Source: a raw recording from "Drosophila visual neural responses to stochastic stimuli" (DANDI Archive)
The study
The authors image neurons of the motion-detection circuit in the optic lobe of living fruit flies viewing visual stimuli. They alter ion channel expression in single cell types to ask how input timing sets the speed tuning of the direction-selective T4 (light edges) and T5 (dark edges) cells.

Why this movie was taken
The collection compares responses of cell types across manipulations and controls. Here a female fly expresses the bacterial sodium channel NaChBac in Tm3, an excitatory medulla input to T4. Tm3 neurons carry GCaMP6f (brighter when calcium rises), imaged by two-photon at 930 nm. One grey fluorescence panel. Visual stimuli were used in the session, but what was shown during this clip is not stored; horizontal stripes or uniform flicker are probably stray stimulus light. The clip is an excerpt (raw frames 4345-5124 of 11577), 0 to 59.69 s, 195 frames of 4 averaged raw frames (about 0.31 s each), so fast changes are blurred. Timing assumes 13 Hz; the series header says 3 Hz. Stored frames appear already motion-corrected, which can leave black margins and jumps; smoothed 1 px, fixed contrast, no bleaching correction. Scale not recorded; orientation may be rotated or mirrored.

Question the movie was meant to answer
How does Tm3 calcium fluorescence behave over time, and where, when NaChBac is expressed in these cells?

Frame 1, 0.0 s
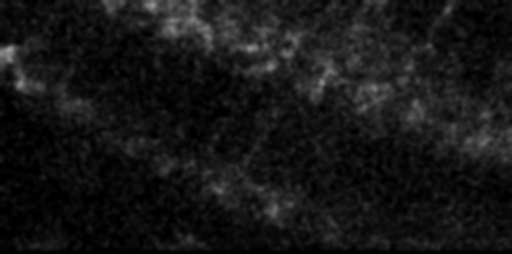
Tm3 neurons carry brightness-increment signals through the medulla. In other work, they receive input from lamina cells, chiefly L1, through outer branches wide enough to span several visual columns, and send a neurite inward to the deep medulla, where they excite T4 dendrites; their deep processes sit between columns rather than one per column (PMC5435463). T4 compares inputs of differing timing, so the time course of Tm3 depolarisation helps set its speed tuning. NaChBac tests this: it inactivates 10-100 times more slowly than eukaryotic sodium channels and often adds plateaus longer than 100 ms, though in fly Kenyon cells it lowered calcium responses (PMC12487611). GCaMP6f reports the resulting calcium, not voltage itself.

Here the Tm3 arbors form two roughly parallel strata, one broad and brighter, one thinner and dimmer, separated by dark neuropil. A faint oblique process between them fits a neurite linking arbors of the same cells. The strata are probably two medulla layers, though this cannot be settled without a scale or orientation. Within each stratum, brighter clumps probably mark individual arbors or varicosities, brightest at one end of the thin stratum.

Overall fluorescence is low and patchy, with no stratum-wide calcium rise evident. One frame cannot separate active terminals from those with more indicator or better focus, so it serves as a reference, not a proven resting state.

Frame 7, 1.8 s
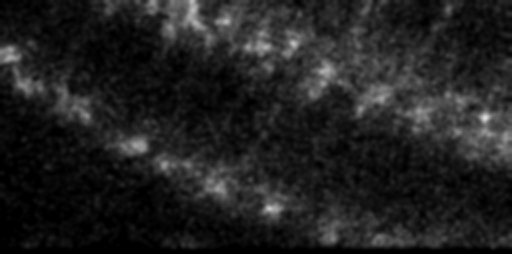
Tm3 neurons across much of the field now raise their calcium together. GCaMP6f signal stays low or dips slightly until about 0.6 s, then climbs over roughly a second in both strata. The first hint comes at 0.9 s at the same end of both layers, the end opposite the thin stratum's bright tip, as expected if the same cells supply both. The thin stratum is clearly brighter along its length by 1.5 s. The tip follows its own course: its clump peaks at 1.5 s and is already fading at 1.8 s while the rest of that stratum holds or climbs.

The neuropil between the strata stays dark, so stray light is an unlikely cause. Clumps largely hold their positions, which favours calcium over a focus shift, although oblique neurites come and go, so slight axial movement may contribute.

The climb outlasts GCaMP6f's own rise time, suggesting continued calcium entry or staggered recruitment of cells. Shared visual drive could cause this, perhaps prolonged by NaChBac, as could spontaneous depolarisation; without stimulus timing or a control, these remain guesses.

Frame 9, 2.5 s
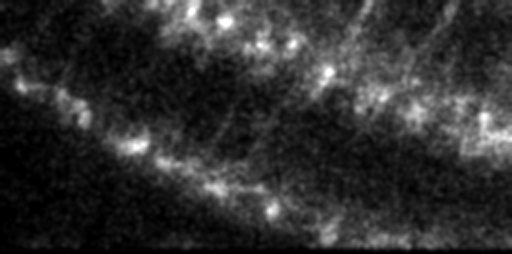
Tm3 calcium keeps rising, so the population response now spans about two seconds. Arbors brighten in both strata through 2.2 s and further by 2.5 s, most clearly in the broad stratum's varicosities and along the middle of the thin one. The clump at the thin stratum's once-brightest end instead fades, so columns do not all follow one time course.

Neurites also emerge on both sides of the broad stratum. One appears to line up across it toward the thin stratum, strengthening the idea that single Tm3 cells supply both layers. Calcium may be rising in these shafts as well as in the arbors, as widespread depolarisation could produce.

However, arbors and shafts also look sharper, so reduced motion or a small axial shift probably adds to their brightness. A slow rise is compatible with NaChBac sustaining depolarisation, but continuing visual drive would look similar.

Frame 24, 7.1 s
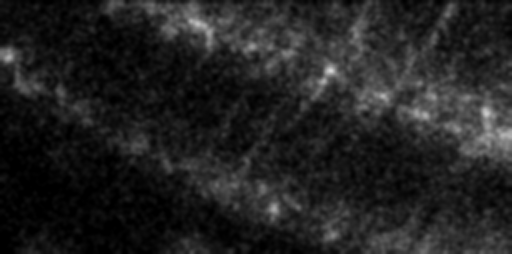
Tm3 calcium holds a plateau through most of this interval and then falls, ending the rise noted earlier. A brief dip at 4.0 s is shared by both strata and is largely recovered by 4.3-4.9 s, so it could be motion. The order of decline is spatial: thin-stratum varicosities toward the once-bright tip sag from 2.8 s onward, the middle holds to about 5.5 s, and the end opposite the tip peaks latest, near 5.2-5.8 s, in both strata. From about 6.5 s most arbors drop quickly; the broad stratum's central varicosity loses about a third of its signal by 7.1 s, and the broad far end loses least.

The slow part of the decline is therefore mostly a matter of different cells letting go at different times, not of one slow decay. Visual drive ending at different times along the strata could do this, and so could cells that clear calcium at different rates; NaChBac need not be invoked.

The last drop is less secure. The thin stratum becomes more diffuse and some arbors change shape, so a small axial shift may exaggerate it. Neurites stay visible, and one now runs from the central varicosity almost to the thin stratum, strengthening the case that single Tm3 cells supply both layers.

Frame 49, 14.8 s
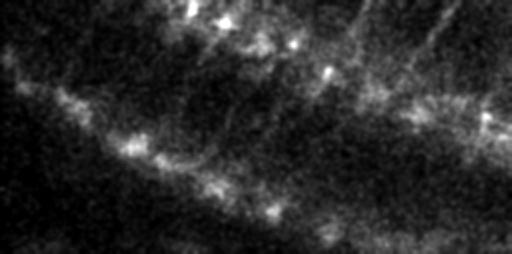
Tm3 neurons go through an uneven trough and then a second abrupt calcium rise. Calcium falls in most arbors to 8.3 s, but the trough is not silent: the middle of both strata rebounds briefly at 8.9-9.2 s, and the central broad-stratum varicosity and its thin-stratum partners begin to recover by 10.8 s. Between 11.7 and 12.0 s nearly all arbors jump, most strongly in the half of the thin stratum toward its once-bright tip and at the near end of the broad one. They stay raised to 14.8 s, apart from short dips shared across both strata near 12.6 and 14.2-14.5 s that may be motion.

The same clumps are faintly visible before the jump, so calcium entry explains it better than refocusing, although altered arbor shapes around 7-8 s suggest that an axial shift contributed to the trough.

The thin stratum's tip behaves oppositely, bright at 8.3 s and dim during the rise, much as it faded in the first one. Its cells may see another part of the stimulus, or drift in focus.

GCaMP6f decay alone cannot hold this plateau, and in other neurons NaChBac plateaus are described as lasting upwards of 100 ms (PMC12487611). Continued or repeated depolarisation is therefore likely, whether visual or spontaneous.

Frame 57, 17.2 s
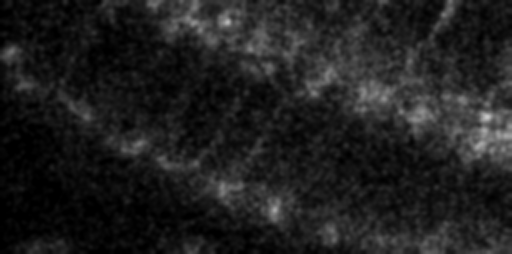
The raised calcium state in Tm3 neurons ends here, after a last peak, about five seconds after it began. After a brief dip at 15.1-15.4 s, shared by both strata and possibly due to motion, calcium is high again at 15.7-16.0 s. It then drops between 16.3 and 17.2 s along the thin stratum and at the broad stratum's near end. The fall takes a little over a second, no faster than the first one, so calcium entry probably stops over that time, as a stimulus change or the end of a depolarised bout could cause.

The thin stratum's end is not simply opposite in behaviour, as I suggested earlier: it brightens too, peaking near 16.3 s, just after its neighbours. That lag fits cells being driven in sequence, though focus drift could mimic it.

The far end of the broad stratum and a neurite beyond it stay bright, which argues against uniform signal loss. Some near-end varicosities change shape, however, so an axial shift may exaggerate the drop.

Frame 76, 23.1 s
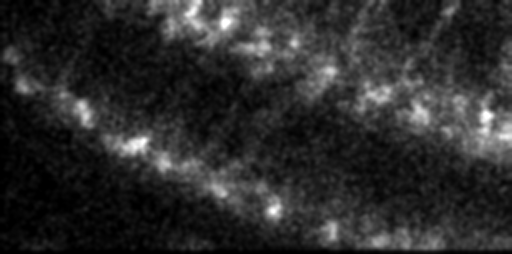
Tm3 neurons empty most of their calcium, pass through a restless trough, then enter a third population-wide rise. The broad stratum's far end, still bright at 17.2 s, is largely down by 18.2 s, so its cells shut off just after the others. The trough contains small calcium events in different places: the central varicosities of both strata rebound at 18.5 s, the thin half near the tip and its broad near-end partners at 19.4-19.7 s. From 21.5 s both strata brighten together within about a second and hold or climb to 23.1 s. Neurites beyond the broad stratum brighten too, and clumps return in their earlier places, which favours calcium entry over refocusing.

The thin stratum's end fires first: it is bright at 21.2 s while its neighbours remain dim, and fades as they rise. I suggested earlier that it lags; here it leads, so its cells probably meet a different phase of the drive.

The second and third rises begin 10 s apart, and the steep part of the first, near 2 s, fits the same spacing. That regularity fits a repeating stimulus better than irregular NaChBac-driven events, although a slow intrinsic rhythm remains possible. NaChBac's contribution cannot be separated without a control.

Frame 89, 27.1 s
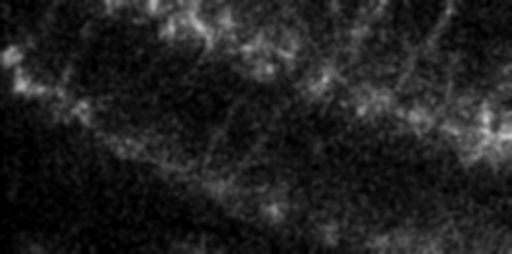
Tm3 neurons sustain their third calcium rise for about four seconds, then let it go unevenly. Both strata stay high to 25.2 s except for a brief shared dip at 24.3 s, which also dims the shafts and is probably motion. Calcium then subsides, most completely along the middle of the thin stratum by 27.1 s. The plateau's length resembles the second one, which favours a recurring drive.

The columns again shut off at different times: the broad stratum's far end stays bright, as it did after the second rise. The thin stratum's end strengthens to 25.2 s and outlasts its neighbours, so its "lead" and "lag" in my earlier notes may both reflect one offset within a repeating cycle.

Parallel neurites now span the gap between strata, as expected of columnar cells supplying both layers. They remain visible as the thin arbors dim, so shaft visibility is a poor guide to calcium, and a slight axial shift may exaggerate the fall.

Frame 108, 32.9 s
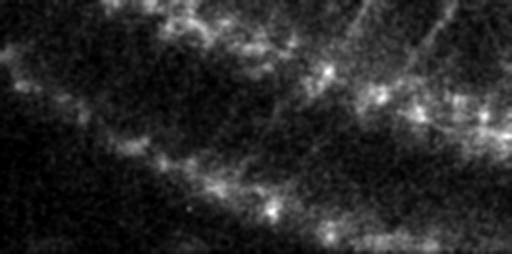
Tm3 neurons complete another trough and begin a fourth calcium rise, which recruits only part of the population fully. The broad stratum's far end, the last to stay high, has largely dimmed by 28.0 s, and most arbors remain low through 31.1 s. During this trough the thin stratum's tip stays active: it peaks at 27.7 s, dips at 28.6-28.9 s and flares again at 30.2-30.5 s, the second time with the arbors just inside it and with a spot at the broad stratum's near end. It then fades as calcium climbs elsewhere.

The new rise appears by 32.0 s in the middle of both strata and by 32.9 s has reached their far parts. The half of the thin stratum nearer the tip and its oblique partners at the broad near end gain far less than in earlier rises, about half as much signal. That the same stretch is weak in both layers fits single cells supplying both, and points to weaker drive or recovery from their recent burst.

The rise again begins about 10 s after the last, and the thin end again precedes it, which strengthens the case for a repeating visual drive reaching cells at different phases. Opposite changes within one stratum argue against uniform signal loss, though tissue tilt could contribute. NaChBac's role remains unresolved.

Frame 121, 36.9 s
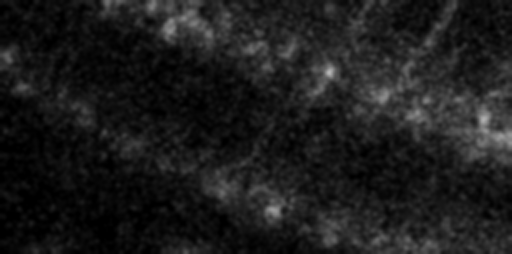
Tm3 neurons hold their fourth calcium rise for about four seconds, mainly in the middle and far parts of both strata, and then let it go, again about 10 s after the previous decline. Calcium stays high there through 35.7 s apart from a dip at 34.8 s shared by all these arbors, possibly motion. The tip-side part of the thin stratum, which joined only weakly, fades after a small brightening at 33.5 s. From 36.0 s the decline is staggered: the broad stratum's central varicosity has lost about 40% by 36.9 s, while the thin stratum's bright central varicosity stays high to 36.6 s before it too drops.

The staggered shut-off fits a drive that leaves cells at different times. With cells still partly loaded at 36.9 s, the fall is not yet complete, so it is too early to say whether NaChBac-supported depolarisation outlasts that drive.

The broad stratum's far end remains one of its brightest regions. Shafts dim too, so movement may exaggerate the drop, but arbors keep their places and a fine neurite between strata is still resolved, which argues against complete defocus. The recurring timing favours visual drive, without excluding an intrinsic rhythm.

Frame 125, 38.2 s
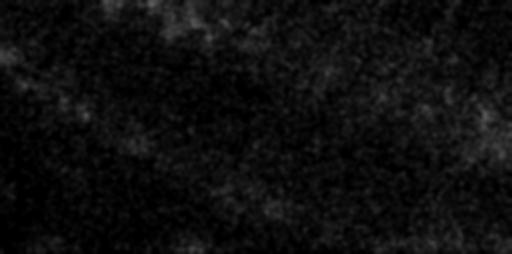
Tm3 neurons finish clearing calcium from their fourth rise and enter the deepest trough so far, about 10 s after the last one. The middle cells empty abruptly: the broad stratum's central varicosity loses about half its signal between 36.9 and 37.2 s and most of the rest by 37.8 s, and the thin stratum's central varicosity falls with it. The broad stratum's far end holds on longest, still clear at 37.2 s and down to a faint remnant by 38.2 s, so its usual lag persists.

A loss this quick is close to GCaMP6f's own decay, so calcium entry has probably almost stopped, with little sign of a long NaChBac-supported tail in most cells. The thin stratum's once-bright end was already low and changes little, and the broad stratum's near end falls to about half, below its level in earlier troughs. Neurites fade along with the arbors, so a small axial shift may deepen the trough, but it would not easily explain this order.

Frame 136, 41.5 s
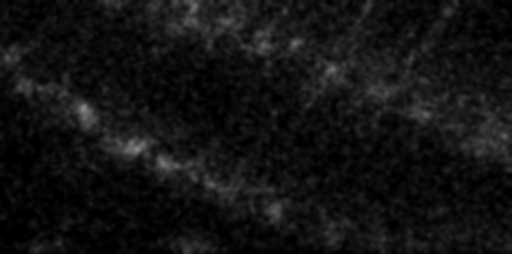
Tm3 cells at and just inside the thin stratum's once-bright tip fire a brief, strong calcium burst before any general rise. After the deepest trough at 38.8 s, these arbors stir at 39.4 s, triple by 39.7 s and stay high at 40.0 s, together with the broad stratum's near end, while arbors elsewhere brighten only weakly. The pairing across layers, and a neurite leading from the flaring arbors toward the broad stratum at 40.3 s, fit single cells supplying both strata. As the burst fades, a weaker event follows at 40.6 s in the central and far arbors, as if the drive had moved on along the strata.

The burst largely fades by 40.9 s, so NaChBac does not force every depolarisation into a long plateau here. Its timing, about 10 s after the 30.2 s flare, supports a repeating visual drive with a brief phase for these cells, though an intrinsic rhythm is not excluded.

By 41.5 s a weaker rise begins in the half of the thin stratum nearer the tip and only faintly in the central broad stratum, probably the fifth cycle starting. The extreme tip does not join it.

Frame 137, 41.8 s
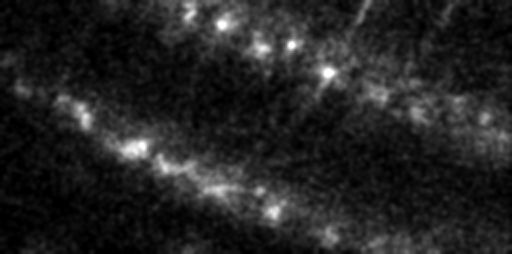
Tm3 neurons now enter their fifth population-wide calcium rise in earnest, on the roughly 10 s schedule of the earlier ones. Within one 0.3 s step, varicosities brighten two- to threefold along the thin stratum and, in register, through the near and central parts of the broad one. The shared onset fits cells supplying both layers, and its timing again favours a repeating visual drive, though a slow intrinsic rhythm remains possible.

Not all cells join equally. The extreme tip of the thin stratum stays low, and the broad stratum's far end gains less than the centre, though its signal also nearly doubles, so these cells probably meet the drive at other phases or more weakly.

GCaMP6f can rise this fast, but the step may overstate calcium entry: arbors also sharpen, and one neurite beyond the broad stratum strengthens much more than its neighbour, suggesting less motion or a small axial shift. A fast onset says little about NaChBac, whose slow inactivation should chiefly affect how long depolarisation lasts.

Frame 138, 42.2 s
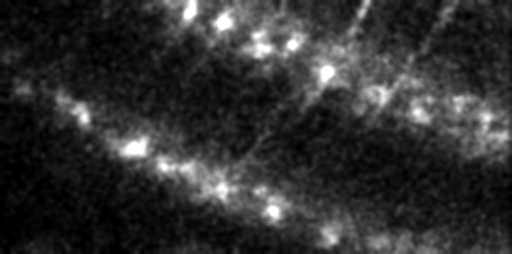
Tm3 cells at the broad stratum's far end now catch up with the fifth calcium rise, gaining most of their signal about 0.3 s after the middle cells gained theirs. The far varicosities nearly double in this step, while the central arbors of both strata climb by a further quarter to a third and the thin stratum's tip stays low. These far cells also tended to switch off last in earlier cycles, so a late start fits a recurring drive reaching them later. The lag is not firm, because the first rise appeared there first.

Some of the gain is probably not calcium. Neurites sharpen at the same moment: one now passes through the far half of the broad stratum beside a ring-shaped arbor, and another runs from the central varicosity almost to the thin stratum. Less motion or a small axial shift would reveal both shafts and arbors, although calcium entering the shafts could contribute. The second neurite again supports single cells supplying both layers. NaChBac's effect remains unresolved at this early stage of the rise.

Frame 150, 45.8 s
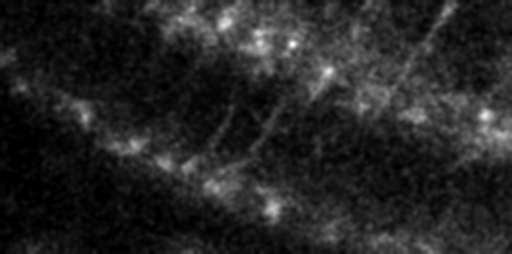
Tm3 neurons sustain their fifth calcium rise for more than three seconds after an early peak. Thin-stratum varicosities are highest at 42.2-42.5 s, lose a quarter or more by 43.4 s, partly recover at 44.0 s and then hold a lower plateau to 45.5 s. The broad stratum's central varicosity and most near-end varicosities follow the same course, staying bright to 45.5 s. The far end rises more slowly, reaching its own plateau by 42.8 s without an early peak. At 45.8 s nearly all arbors drop together. The far end's different shape of response fits cells meeting a recurring drive later than the middle.

An early peak followed by a lower plateau could reflect adaptation of Tm3 or its inputs, or NaChBac inactivating under continued drive; the frames cannot separate these.

Two neurites between the strata stand out at 45.8 s while the arbors they approach are dim, so simple defocus is unlikely. Another shaft beyond the broad stratum's centre has weakened, however, so a small axial shift may exaggerate the drop.

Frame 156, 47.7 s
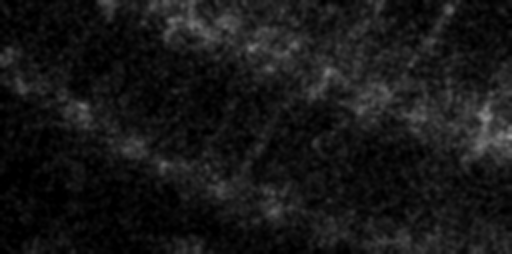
Tm3 neurons end their fifth calcium rise here, over about two seconds. The broad stratum's central varicosity holds the level it had reached by 45.8 s until 46.5 s, then loses a third of it by 46.8 s and about half by 47.7 s. Thin-stratum and near-end arbors fade more steadily from 45.8 s.

The fall again comes about 10 s after the last, and the broad stratum's far end again outlasts its neighbours, still bright at 47.1 s and only partly dimmed by 47.7 s. Thin-stratum arbors toward the once-bright end also keep more of their signal than the middle. This repeated order fits a recurring visual drive leaving cells at different times. The decline is the slowest of the later cycles, so calcium entry probably winds down rather than stopping at once; fading input or a lingering NaChBac current could each do this. Neurites fade too, so a small axial shift may deepen the loss.

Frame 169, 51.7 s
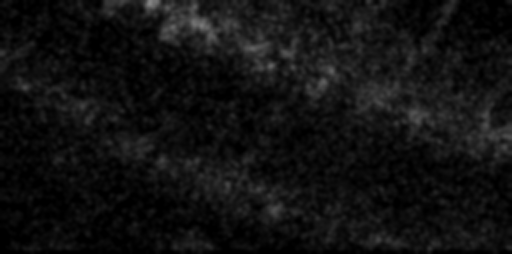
Tm3 neurons clear most of the calcium left from their fifth rise and settle into a trough, but part of the expected sequence is missing. The broad stratum's far end, again last to let go, loses its brightest varicosities by 48.3 s. A partial rebound at 49.8 s brightens the central broad-stratum varicosity and its partners in the thin stratum, then is gone by 50.5 s. Neurites beyond the broad stratum sharpen at the same moment, so a brief calcium event cannot be separated from a small axial shift.

The cells at and near the thin stratum's once-bright end do not flare near 50 s, as they did at 30.2 and 40.0 s. They stay low, and their partners at the broad stratum's near end show no flare either, only a steady glow. The two regions thus still behave as a pair, but the flare is not part of every cycle; weaker drive or drift out of focus could remove it.

No general sixth rise is evident by 51.7 s. The low calcium suggests NaChBac is not locking most of these cells in a depolarised state.

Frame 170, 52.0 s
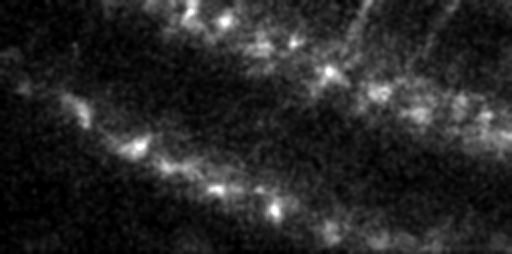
Tm3 neurons begin their sixth population-wide calcium rise, 10 s after the fifth, so the main rhythm survives even though the flare near the thin stratum's tip was missing. Within 0.3 s, varicosities brighten several-fold along the middle of the thin stratum and through the broad one. The extreme tip stays dim, as at 41.8 s. The broad stratum's far end rises with its neighbours this time, about threefold, so its late start in the fifth rise is not repeated. The regular timing favours recurring visual drive, without excluding an intrinsic rhythm.

GCaMP6f can rise this fast, but calcium probably does not explain the whole step. Diffuse arbors become crisp, near-end clumps change shape, and one neurite beyond the broad stratum strengthens more than its neighbour, so an axial shift or reduced motion probably contributes. NaChBac's influence on duration cannot be judged from this onset.

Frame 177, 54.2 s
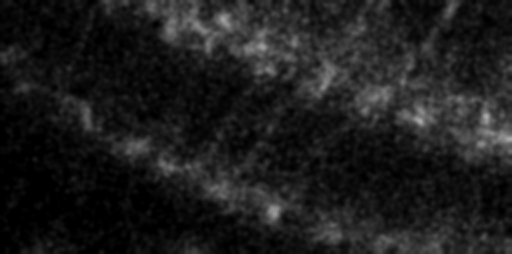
Tm3 neurons bring their sixth calcium rise to an early peak and then let it sag, most strongly in the thin stratum. Its arbors are highest at 52.0-52.3 s, fade by 53.2-53.5 s, partly recover at 53.8 s and dim again by 54.2 s. The broad stratum's central varicosity holds to 52.9 s before following. Its far end gains slightly more at 52.3 s and sags least, but it too dips, losing about a quarter by 54.2 s.

An early peak followed by decline has now occurred in two successive cycles. Adaptation, fading input or NaChBac inactivation could cause it. However, the dips at 53.5 and 54.2 s come with changed near-end arbor shapes and a blurred or fading neurite beyond the central varicosity, and they reach every region at once, so an axial shift probably deepens them. The fifth rise also recovered after sagging, so this one may not be over.

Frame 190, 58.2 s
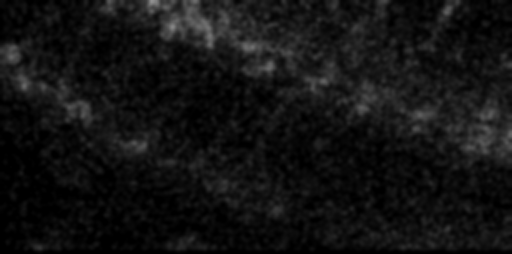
Tm3 neurons recover from their sag and sustain the sixth calcium rise, then shut off abruptly, again about 10 s after the previous fall. Both strata remain active to 56.6 s, with bright varicosities at 56.0 s, and begin to fall at 56.9 s. By 57.5 s the middle of the thin stratum and the central broad stratum have lost most of their signal, the far broad end about half. The fall takes about a second, so calcium entry probably stops quickly, with little sign of a long NaChBac tail.

Until the fall, arbors repeatedly lose and regain sharpness while neurites beyond the broad stratum come and go, so the tissue probably shifts in depth. Part of the sag at 54.2 s is therefore probably positional.

The far end, usually last off, lags its neighbours only slightly. The thin stratum's tip flares at 55.4-55.7 s, while most arbors dip; the arbors just inside it and their partner spot at the broad near end then brighten at 56.6 s, as the centre starts to dim. This selective, paired timing suggests cell-specific drive, though tilt may contribute.

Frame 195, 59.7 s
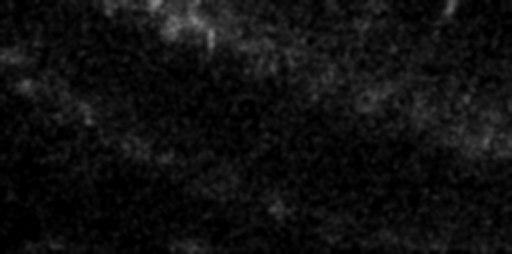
Tm3 neurons settle into the trough after their sixth calcium rise, and the clip ends before a seventh, which the roughly 10 s rhythm would place near 62 s. Calcium drains from the thin stratum's once-bright end, whose varicosities lose much of their signal by 58.8-59.1 s, so the activity that outlasted the middle cells also stops. The broad stratum's far end keeps only a faint remnant through 59.4 s, little more than its neighbours.

The broad stratum's near end stays brightest throughout. Steady signal there, without decline, is better explained by more indicator or a higher resting calcium than by continued drive. At 59.7 s a fine process there and a neurite beyond the broad stratum sharpen while nearby arbors blur, probably a small axial shift.

Overall, these Tm3 cells alternate between raised and low calcium, about five seconds each, with timing that differs along the strata. They return to low levels with NaChBac present, so it does not lock most of them depolarised; whether it prolongs each rise needs stimulus timing and matched control flies.

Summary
Tm3 neurons carry brightness-increment signals through the medulla to T4; GCaMP6f reports their calcium. Their arbors form two strata, probably medulla layers, joined by fine neurites, as expected if the same cells supply both. Calcium rose across both strata six times. After a first climb starting near 0.6 s and steepest near 2 s, rises began near 12.0, 22, 32, 41.8 and 52.0 s, a period of 10.0 s, and each lasted about 4-5 s, ending near 6.8, 16.6, 26.5, 36.5, 46.5 and 57 s. Short events also interrupted the troughs. Timing varied along the strata: on average the far end ran about 0.8 s behind the tip-side half, equally in both layers, while the thin stratum's tip flared separately, for example at 21.2, 30.2, 40.0 and 55.4 s. The fourth rise was about half as strong in the tip-side half. A repeating visual drive is the likeliest cause, because a period near 10 s also appears in a second NaChBac fly and in a control fly without a manipulation. Small axial shifts probably exaggerated several steps and sags, but arbors largely kept their places and neighbouring regions changed oppositely.

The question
The movie answers it partly. With NaChBac expressed, Tm3 calcium alternates between raised and low states in both strata, most clearly in the middle and far parts. The far end stays high at 17.2 and 47.7 s while the middle dims; troughs at 38.2 and 59.7 s show that most cells return to low calcium. Falls took roughly 0.6-2 s, slowest in the fifth cycle, so NaChBac does not lock most cells depolarised. The rhythm itself does not require NaChBac: the control fly's most rhythmic arbors also spent about half of each 10 s cycle raised. Another NaChBac fly showed no clear rhythm, so flies or fields of view differ. Whether the channel enlarges or prolongs each rise cannot be told, because stimuli and imaged regions were not matched; in Kenyon cells it even lowered calcium responses (PMC12487611). The interval assumes 13 Hz; at the header's 3 Hz it would be about 43 s.

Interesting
1. The far end of both strata lags the tip-side half by about 0.8 s, seen mostly as a late shut-off, for example at 17.2, 27.1 and 47.7 s. These cells may view a later part of a moving stimulus or clear calcium more slowly. I am fairly confident of the order, not the cause. Mapping receptive fields, then giving full-field flashes, would separate these.

2. Cells at and near the thin stratum's tip flare during troughs at 30.2 and 40.0 s with a partner spot at the broad near end, but both miss a flare near 50 s. They could have a different stimulus phase, or variable NaChBac-assisted events; confidence is moderate because focus may drift. Volumetric imaging with a calcium-insensitive marker, in darkness and with stimuli, with and without NaChBac, would test this.

3. Each stretch of the thin stratum shares its private fluctuations, those left after removing the common rhythm, with the stretch of broad stratum that the oblique neurites point to. The weak fourth rise in one matched pair is an example. This suggests that calcium rises together throughout single Tm3 cells, with moderate confidence, since tilt could also affect matched regions. Sparse labelling with fast voltage and calcium imaging could compare layers within one cell.

